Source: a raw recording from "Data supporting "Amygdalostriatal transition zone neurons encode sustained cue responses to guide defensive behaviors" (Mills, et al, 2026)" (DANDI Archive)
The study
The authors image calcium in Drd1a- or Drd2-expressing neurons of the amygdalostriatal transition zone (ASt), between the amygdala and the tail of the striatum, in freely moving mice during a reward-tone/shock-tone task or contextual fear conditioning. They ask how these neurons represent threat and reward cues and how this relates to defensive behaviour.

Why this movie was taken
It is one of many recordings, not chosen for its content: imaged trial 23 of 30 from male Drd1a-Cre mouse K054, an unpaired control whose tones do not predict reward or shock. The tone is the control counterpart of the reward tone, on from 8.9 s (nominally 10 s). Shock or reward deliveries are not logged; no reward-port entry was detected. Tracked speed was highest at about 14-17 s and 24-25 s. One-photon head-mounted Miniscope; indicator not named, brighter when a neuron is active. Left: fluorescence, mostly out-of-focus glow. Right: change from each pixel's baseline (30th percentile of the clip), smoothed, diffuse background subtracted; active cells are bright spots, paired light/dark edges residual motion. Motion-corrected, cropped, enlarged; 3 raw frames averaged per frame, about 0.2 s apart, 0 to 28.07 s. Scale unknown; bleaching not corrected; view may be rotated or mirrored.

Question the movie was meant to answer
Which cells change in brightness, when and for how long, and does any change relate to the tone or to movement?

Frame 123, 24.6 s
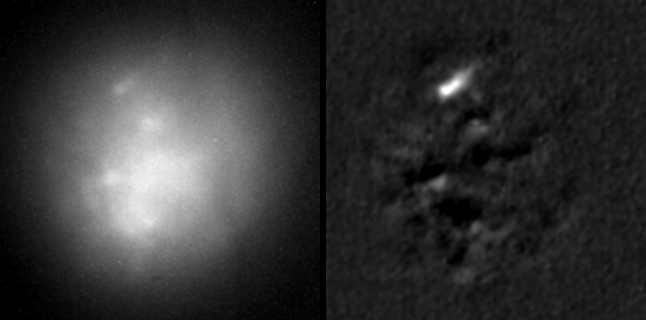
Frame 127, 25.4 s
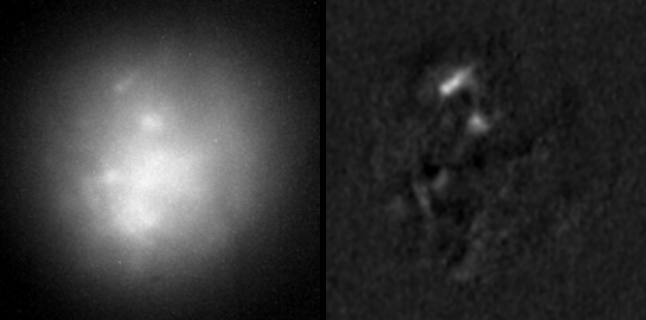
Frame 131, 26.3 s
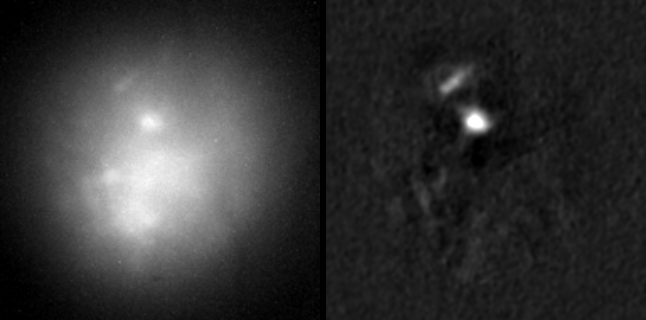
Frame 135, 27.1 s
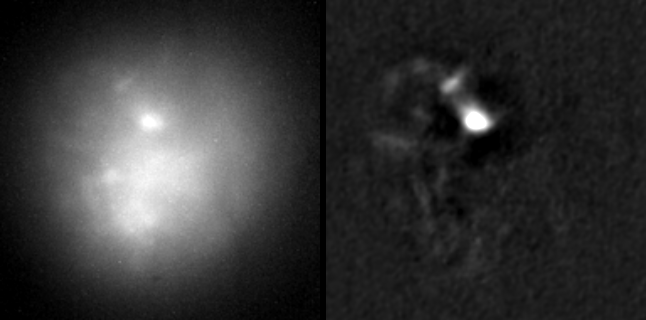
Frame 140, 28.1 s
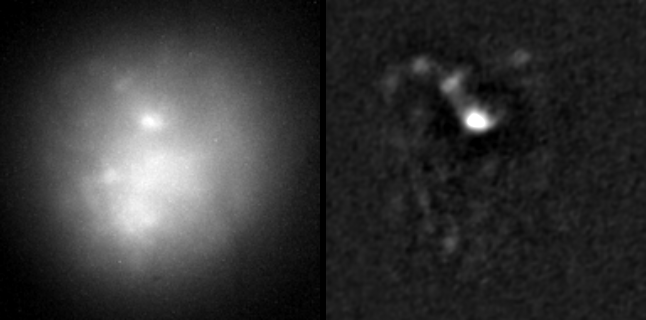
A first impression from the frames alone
Much of the group of cells raised at 0 s is raised again in the last 1.5 s. Seen: at 0.0-1.0 s the main cell and upper neuron are raised, with faint spots on both sides beyond the upper neuron. At 26.9-28.1 s the main cell and the fading upper neuron are raised, and faint spots reappear at what look like the same two flanking sites. At least one further spot has no clear early partner. Most of these faint sites are quiet from about 6 to 26 s. Established: striatal projection neurons can fire in recurring, spatially clustered groups. Inference: this could be one co-active ensemble seen twice, about 27 s apart. Onsets at the start are cut off, and at the end the cells rise at different times. Alternatives are a shared focal plane at both ends of the clip, or background-subtraction effects around the very bright main cell. The early match argues against subtraction alone, because the main cell was dimmer then.

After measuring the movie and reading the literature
Two faint cells glow at both clip ends
Four of the eight or so bright spots seen fading at the start of a 28-second recording light up again in its last seconds, but only two of these are the faint cells in question, and one repeat in one mouse cannot show whether they work as a group.

The test that would decide whether these cells form a group, their coactivation in mouse K054's other trials, could not be run. What follows is one pair of moments in one trial of one mouse.

A few Drd1a neurons in this field flare for several seconds at a time. Of 30 candidate sites, 8 are raised at the start, 8 at the end and 4 at both. Setting aside the two prominent cells leaves 2 of 6 early faint sites that return. Those two flanks are real signals: quiet mid-clip, well above matched empty positions at both ends, and visible with other filters. They are absent when the main cell is already very bright, so they are not its subtraction halo, and they survive removal of measured displacement.

'Much of the group' is too strong. The brightest faint early spot does not return, and the brightest faint late spot has no clear early partner. The 'upper neuron' is at least two overlapping sources; its late light mixes a fading streak with a small new rise. The left flank lies about 4 panel px off, less than a cell width but more than its error.

At the start most sites are fading, which I infer to be tails of unseen events; a slow start-of-clip decline may contribute, because two other cells' events fade faster. At the end, main rises at 25.4 s, five sites near 27 s, and the right flank at 27.7 s.

Evidence on grouping is mixed. Against: faint-site overlap is unremarkable at most thresholds (p 0.35-0.65 for 20-54 sites at the usual cuts), main flares at 15-17 s with a different partner and no flanks, and the flanks barely covary with each other or with main mid-clip. For: including main and upper, strict thresholds give p below 0.05; start and end overlap more than almost all other window pairs, though these are few independently; both flanks covary modestly with upper; and five onsets cluster. Whole-image similarity is no help: cell-free background resembles the start whenever tissue returns near its starting position.

None of five other mice shows a start/end match, but these are different cells. The source paper's passages I read contain no such analysis. The nearest opened study, of striatum, found unreliable recruitment and little clustering. I favour ordinary sparse activity sampled twice, in windows chosen after looking; a recurring group remains possible but unproven.

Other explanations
1. One recurring ensemble (about 16%). For: the 'Against' items above. Against: strongest faint early and late members not shared; onsets spread from 25.4 to 27.7 s; early onsets unseen; flanks silent when main fires at 15-17 s.
2. Shared tissue position/focus (about 10% as main cause). For: with named cells masked, background similarity to the start falls with displacement from the start position (Spearman -0.75, autocorrelated) and is 0.54 by about 24 s, before the flanks. Against: flanks step up after 26.6 s and survive displacement regression; fine sharpness flat, 1.42-1.50. Axial motion is not otherwise tested.
3. Common gain, light-on or bleaching transient (about 5%). For: early taus of 4-6 s are slower than two other cells' events (2.0-2.2 s), so a slow start-of-clip decline could contribute; raw mean glow falls 3.5% from 0 to 12 s. Against: static contrast times local change predicts about 0.00-0.04 at the flanks against 0.5-1.0 seen; it cannot make the late rise.
4. Background subtraction around main (about 2%). Against: flanks appear with two other filters and are absent at f129-132 with main already +9.0.
5. Neuropil or vessel-shadow texture in the diffuse left-side glow rather than somata (about 5%): possible for the left arc, untested.

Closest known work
Nearest opened: PMC11057506 (passages). Same: microendoscopic calcium imaging of striatal neurons in freely moving mice and the same question; it reports dynamic, unreliable recruitment, low distance-independent correlations and little evidence for compact clusters. Differs: striatum not ASt, GCaMP6f in a sparse SPN/PV population, many events. It cites Barbera 2016, Parker 2018 and Shin 2020 as contrary results from dense populations; not opened.
PMC13592531 (opened, passages): same dataset and cells, cue-averaged; no recurrence found there.
PMC11185645 (abstract only): action-specific striatal ensembles in head-fixed mice.
Left as new: at most one unreplicated start/end overlap in ASt Drd1a neurons.

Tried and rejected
Needed tests. (a) Coactivation across other K054 trials: cannot be run. (b) Overlap beyond chance: run, depends on site list and threshold, mixed. (c) Position: run, explains background similarity, not the flanks. (d) Second filter: flanks pass. (e) Same location: right flank passes, left ambiguous. (f) Single source for 'upper': fails. (g) Mid-clip covariance: flank-flank and flank-main absent, flank-upper 0.38-0.39.
Rejected: 114-site p=0.007, many sites not cells. My earlier assumed counts of 15-17 cells were replaced by the threshold sweep, and an earlier 8% glow loss was in display grey levels; raw loss is 3.5%. Repeated frames: none. Panel saturates on main late, so the left panel was used. First registration attempt failed on a library argument and was redone.
PROCESSING: 3-frame averaging plus 3-frame smoothing blurs onsets by about 0.2-0.6 s in the panel but cannot create a 27 s repeat. The percentile baseline is not needed: flanks show against f31-75 means too. Excerpting matters most: both windows were picked after looking, at the clip ends, where onsets or endings are cut off. Candidate sites were chosen from maxima of the same clip, which favours sites bright at either end. One-photon glow can mix neighbours.

